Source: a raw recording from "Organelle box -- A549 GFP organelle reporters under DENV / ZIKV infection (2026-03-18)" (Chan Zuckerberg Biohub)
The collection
Live A549 human lung adenocarcinoma cells, each well carrying one GFP-tagged organelle marker, were imaged in 3D every 6 h on a spinning-disk confocal in two uninfected wells, a dengue-virus well and a Zika-virus well. For this marker there are 9 dengue fields (C1), 9 Zika fields (D1) and 18 uninfected fields (A1, B1). Fields of one well may overlap and are not independent replicates.

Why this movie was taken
It is one field of dengue well C1, not chosen for what it shows. Left: GFP-tagged MAP4, a microtubule marker, as a maximum projection that may not span the full cell depth (gamma 0.7, reduced in size; the brightest parts can saturate). Right: the same field in label-free phase, reconstructed from brightfield, one plane. Four frames, at 0, 6, 12 and 18 h after the first; filming began a few hours after virus was added, dose not given. 0.353 µm per pixel. No channel reports which cells are infected. Cells can move, divide or detach unseen between frames, and bleaching, drift and focus are uncorrected.

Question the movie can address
What do the MAP4 signal, cell shape and cell number do over 18 h in a dengue-exposed well, and does this differ from the uninfected wells?

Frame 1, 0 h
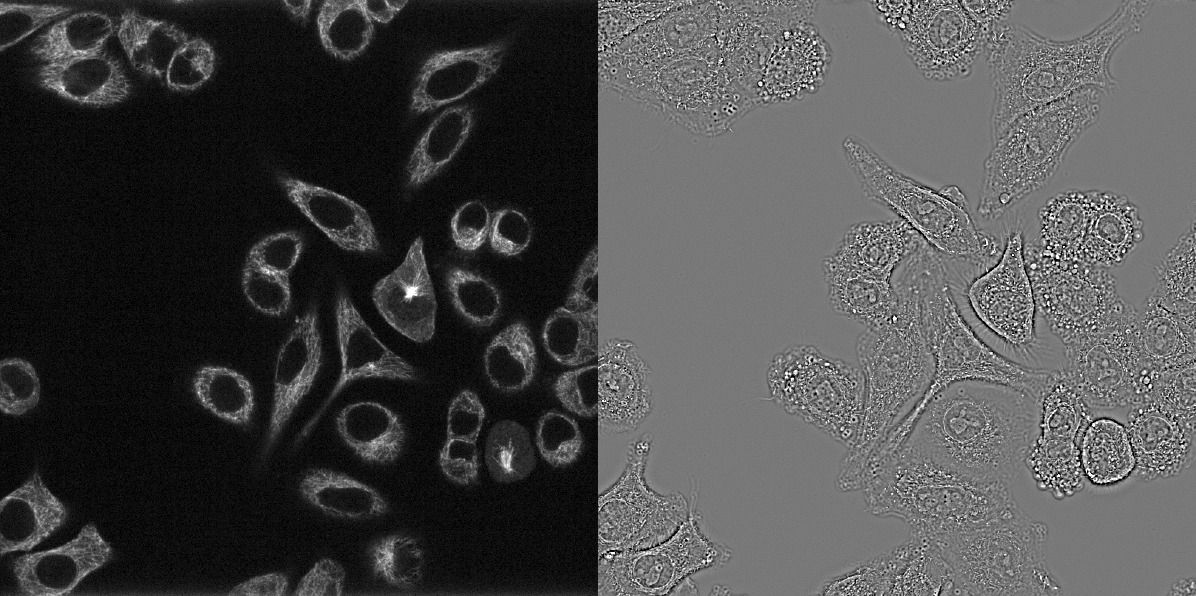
A549 cells, a human lung adenocarcinoma line, build microtubule networks that position organelles, carry vesicles and, at division, become spindles. MAP4 binds along and stabilises microtubules, so GFP-MAP4 reports the polymer plus an unbound pool. Dengue virus replicates on remodelled ER membranes, and in other work flaviviruses reorganise the cytoskeleton around these sites. The experiment asks whether exposure changes this network, cell shape or cell number; only comparison with the uninfected wells can assign a change to virus.

A few hours after virus addition, most cells are in interphase, with MAP4 filaments running through the thicker cytoplasm around dark nuclei; flat margins seen in phase show little MAP4, probably because the projection misses thin edges. Elongated cells align their filaments along the long axis, while rounder cells wrap theirs around the nucleus, sometimes denser on one side. Two cells appear to be in mitosis: one holds a bright aster amid diffuse MAP4 and is pulling in its edges, leaving fine retraction fibres in phase; the other is rounded, with a spindle-like focus. The diffuse signal fits dismantling of the interphase array, since phosphorylated MAP4 is known to detach from microtubules (PMC6743305). Several neighbours have granular margins in phase, but their networks are intact. The one-sided density could be an ordinary centrosomal array, so nothing here identifies infected cells.

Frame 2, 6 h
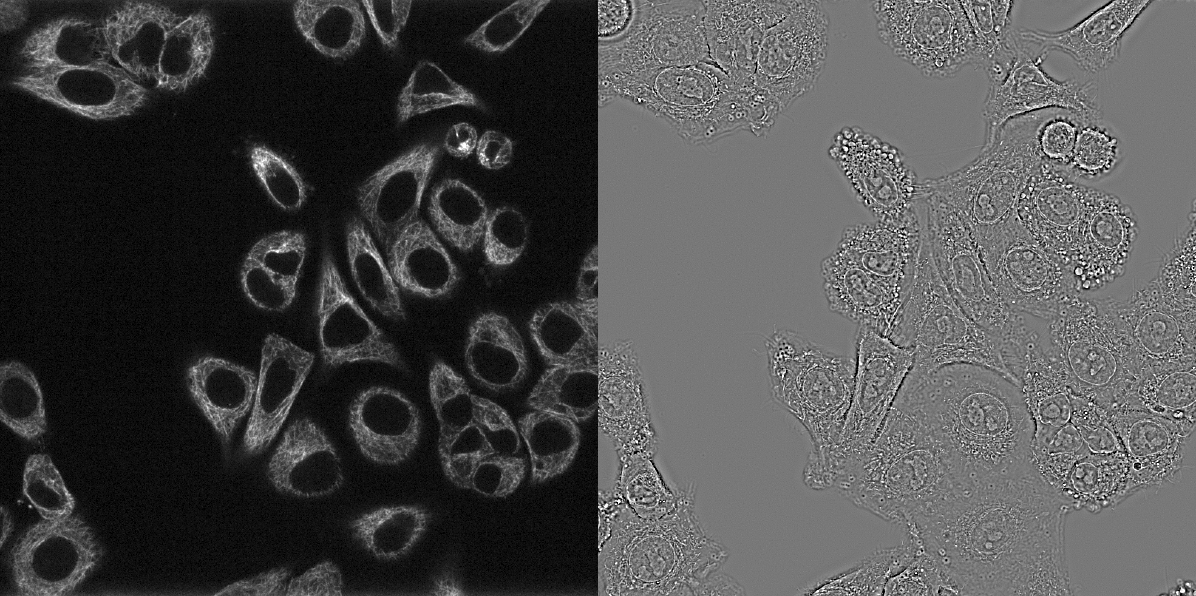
The population is still cycling, and its interphase microtubule networks stay intact. Neither mitotic figure from the first frame remains. Where the rounded cell held its spindle-like focus, two small cells with filamentous MAP4 have joined the neighbouring pair, so that cell probably divided and its daughters rebuilt their arrays. The aster-bearing cell's position is now occupied by well-spread interphase cells, likely its daughters, though the 6 h gap prevents certain tracing. Nearby, a new pair of small, round, adjacent cells with dense MAP4 suggests another recent division. At the corner of the upper-left group a cell has rounded up, with only dim, diffuse MAP4, so it is probably entering mitosis.

What appears to be the formerly elongated cell at the cluster edge has shortened and acquired a beaded margin, while its MAP4 is densest at one pole beside the nucleus. Conversely, a granular cell in the upper-left group appears flatter and smoother, so granularity may be reversible rather than a sign of damage. Thicker, rounder cells also concentrate signal in projection. Nuclei by eye number about 41, against 36 at the start, with no widespread network collapse. That does not exclude infection, and the uninfected wells remain the necessary comparison.

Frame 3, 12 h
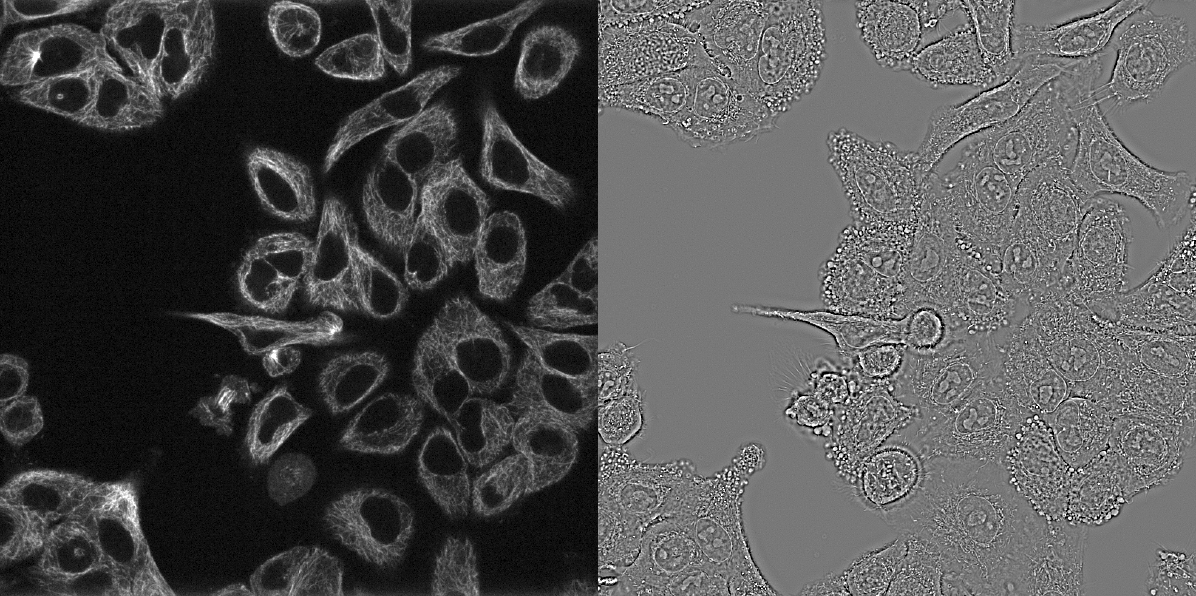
Cells continue to divide and respread, with no sign that their interphase microtubules are collapsing; nuclei now number about 50 by eye. The small, round pair from 6 h is gone. Spread cells with filamentous MAP4 surround that spot, two of them long, but which are the daughters cannot be told. In the upper-left group, one cell has gathered MAP4 into a bright aster beside a coarsely granular nucleus without visible nucleoli, which fits prophase, with chromatin condensing before the cell rounds up. Next to it, two smaller nuclei lie where one large nucleus was at 6 h, probably from a completed division.

The compact cell at the cluster edge has broadened, and its MAP4 now shows filaments all round the nucleus, although its margin remains beaded. MAP4 reaches farther into the margins of most cells here and also in uninfected wells at this time, so imaging depth may contribute.

At the lower-left edge of the cluster, one rounded cell has diffuse MAP4 and condensed, chromosome-like bodies in phase, fitting mitosis. Nearby, a two-lobed, blebbing body has parallel MAP4 bands between its lobes, like the midzone of a cell in late anaphase or cytokinesis; death is less likely. Beside it, two small, round bodies have dense MAP4 foci, one joined to a cell with a long process; they may be recent daughters.

Infection status remains unknown, and ordinary cycling could explain these changes.

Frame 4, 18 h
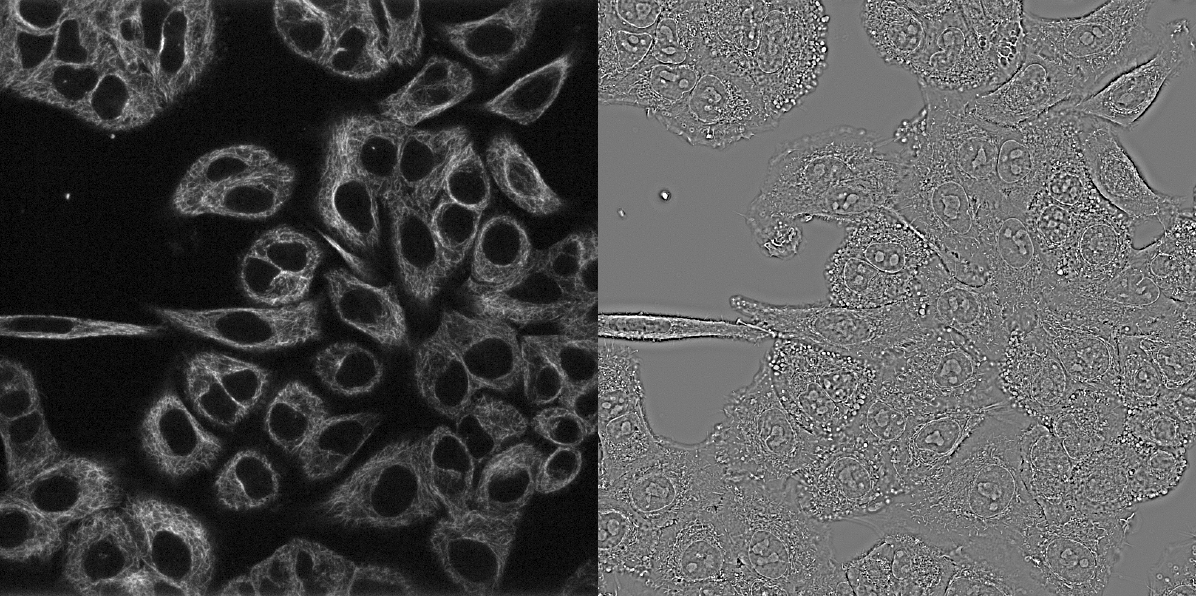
The population keeps proliferating and spreading into a more continuous sheet, and its interphase microtubules stay filamentous to the end of filming. The two-lobed body, the diffuse rounded cell and the small round bodies from 12 h are gone; well-spread cells with complete MAP4 arrays, including an adjacent pair of nuclei, fill that area. This fits completed mitosis and respreading, although detachment and immigration could also contribute. In the upper-left group, two nuclei with nucleoli lie where the aster-bearing cell was, so it probably divided too. No clearly rounded mitotic cell remains.

The compact edge cell has been replaced by a broad, smoother cell or pair with two nuclei. It may have divided and respread, losing its beads, or a neighbour may have moved in. Nearby, a granular cell keeps MAP4 bundles between two nuclei, each with its own envelope and nucleoli in phase. The arrangement has been there since the first frame, so this is a stable binucleate cell or a tightly apposed pair. A slender cell with parallel microtubules has entered from the left, and the lower-left group now meets the main sheet.

Nuclei now number about 60 by eye, and no cytopathic effect is evident. Infection may be sparse, early or tolerated; only the uninfected wells can show whether growth or MAP4 differs.

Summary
MAP4 binds along microtubules and stabilises them. In interphase A549 cells these filaments surround the nucleus and follow the cell's shape; at mitosis the array gives way to a spindle. At 0 h most cells had intact networks. Two appeared mitotic, with diffuse MAP4 around a bright aster or spindle-like focus. By 6 h both figures had gone, small cells with filamentous MAP4 lay where the rounded one had been, another small, round pair had appeared, and a cell at the field corner had rounded up. At 12 h that pair had respread among its neighbours, an upper-left cell held a prophase-like aster, a rounded cell had diffuse MAP4, and a two-lobed blebbing body carried midzone-like bands. By 18 h two nuclei lay where the aster cell had been, and spread cells with full arrays filled the other sites, favouring division and respreading, although detachment and immigration remain possible. A beaded, compact edge cell at 6 h was broader at 12 h, and a smoother cell or pair lay there at 18 h. Throughout, cells enlarged a patchy sheet without general network collapse.

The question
This movie answers partly. MAP4 stays filamentous in nearly all interphase cells, and the exceptions fit mitosis. Cells change shape in both directions, but more are spread and in contact by 18 h: cell cover rises from about 58% to 84% of the field. Nuclei counted by eye rise from about 36 through 41 and 50 to 60, including cells that moved in. Four uninfected fields behave alike: cover rises by 15 to 20 percentage points from 45–55%, nuclei rise about 1.5 to 1.7-fold (1.7-fold here), networks stay filamentous, and rounded mitotic cells and beaded margins also occur. MAP4 signal per labelled area rises modestly in both, and MAP4 spreads farther into cell margins in both, so neither points to virus. No dengue effect stands out, but infected cells are not marked, fields of a well are not independent, and a small or sparse effect could be missed. MAP4 brightness cannot be read as protein amount, given bleaching, focus, cell thickness and projection.

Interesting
1. One granular cell keeps MAP4 bundles between two nuclei from 0 to 18 h. Phase shows two envelopes with separate nucleoli, so this is not one indented nucleus. Cytokinesis may have failed, or two sister cells may be tightly apposed; close nuclear pairs also occur in uninfected fields. The persistence is fairly secure. DNA and membrane labels, imaged every few minutes, would separate these.

2. Small MAP4 spots or rings lie within some dark nuclear spaces at 12 h, and a few at 18 h. Uninfected cells show them too. They could be cytoplasmic channels through the nucleus, or centrosomes above or below it. I am unsure, because projection merges depths. The unprojected stack, with lamin and pericentrin labels, would decide.

3. Granular or beaded margins come and go beside intact microtubule arrays, and some neighbours stay smooth. All four uninfected fields contain them, so virus is not needed to explain them. This could reflect reversible blebbing, vesicle build-up or incomplete spreading. The heterogeneity is clear, but reversal in a single cell is only possible. Faster imaging with membrane and actin markers, then viral antigen staining in dengue and uninfected wells, would test it.

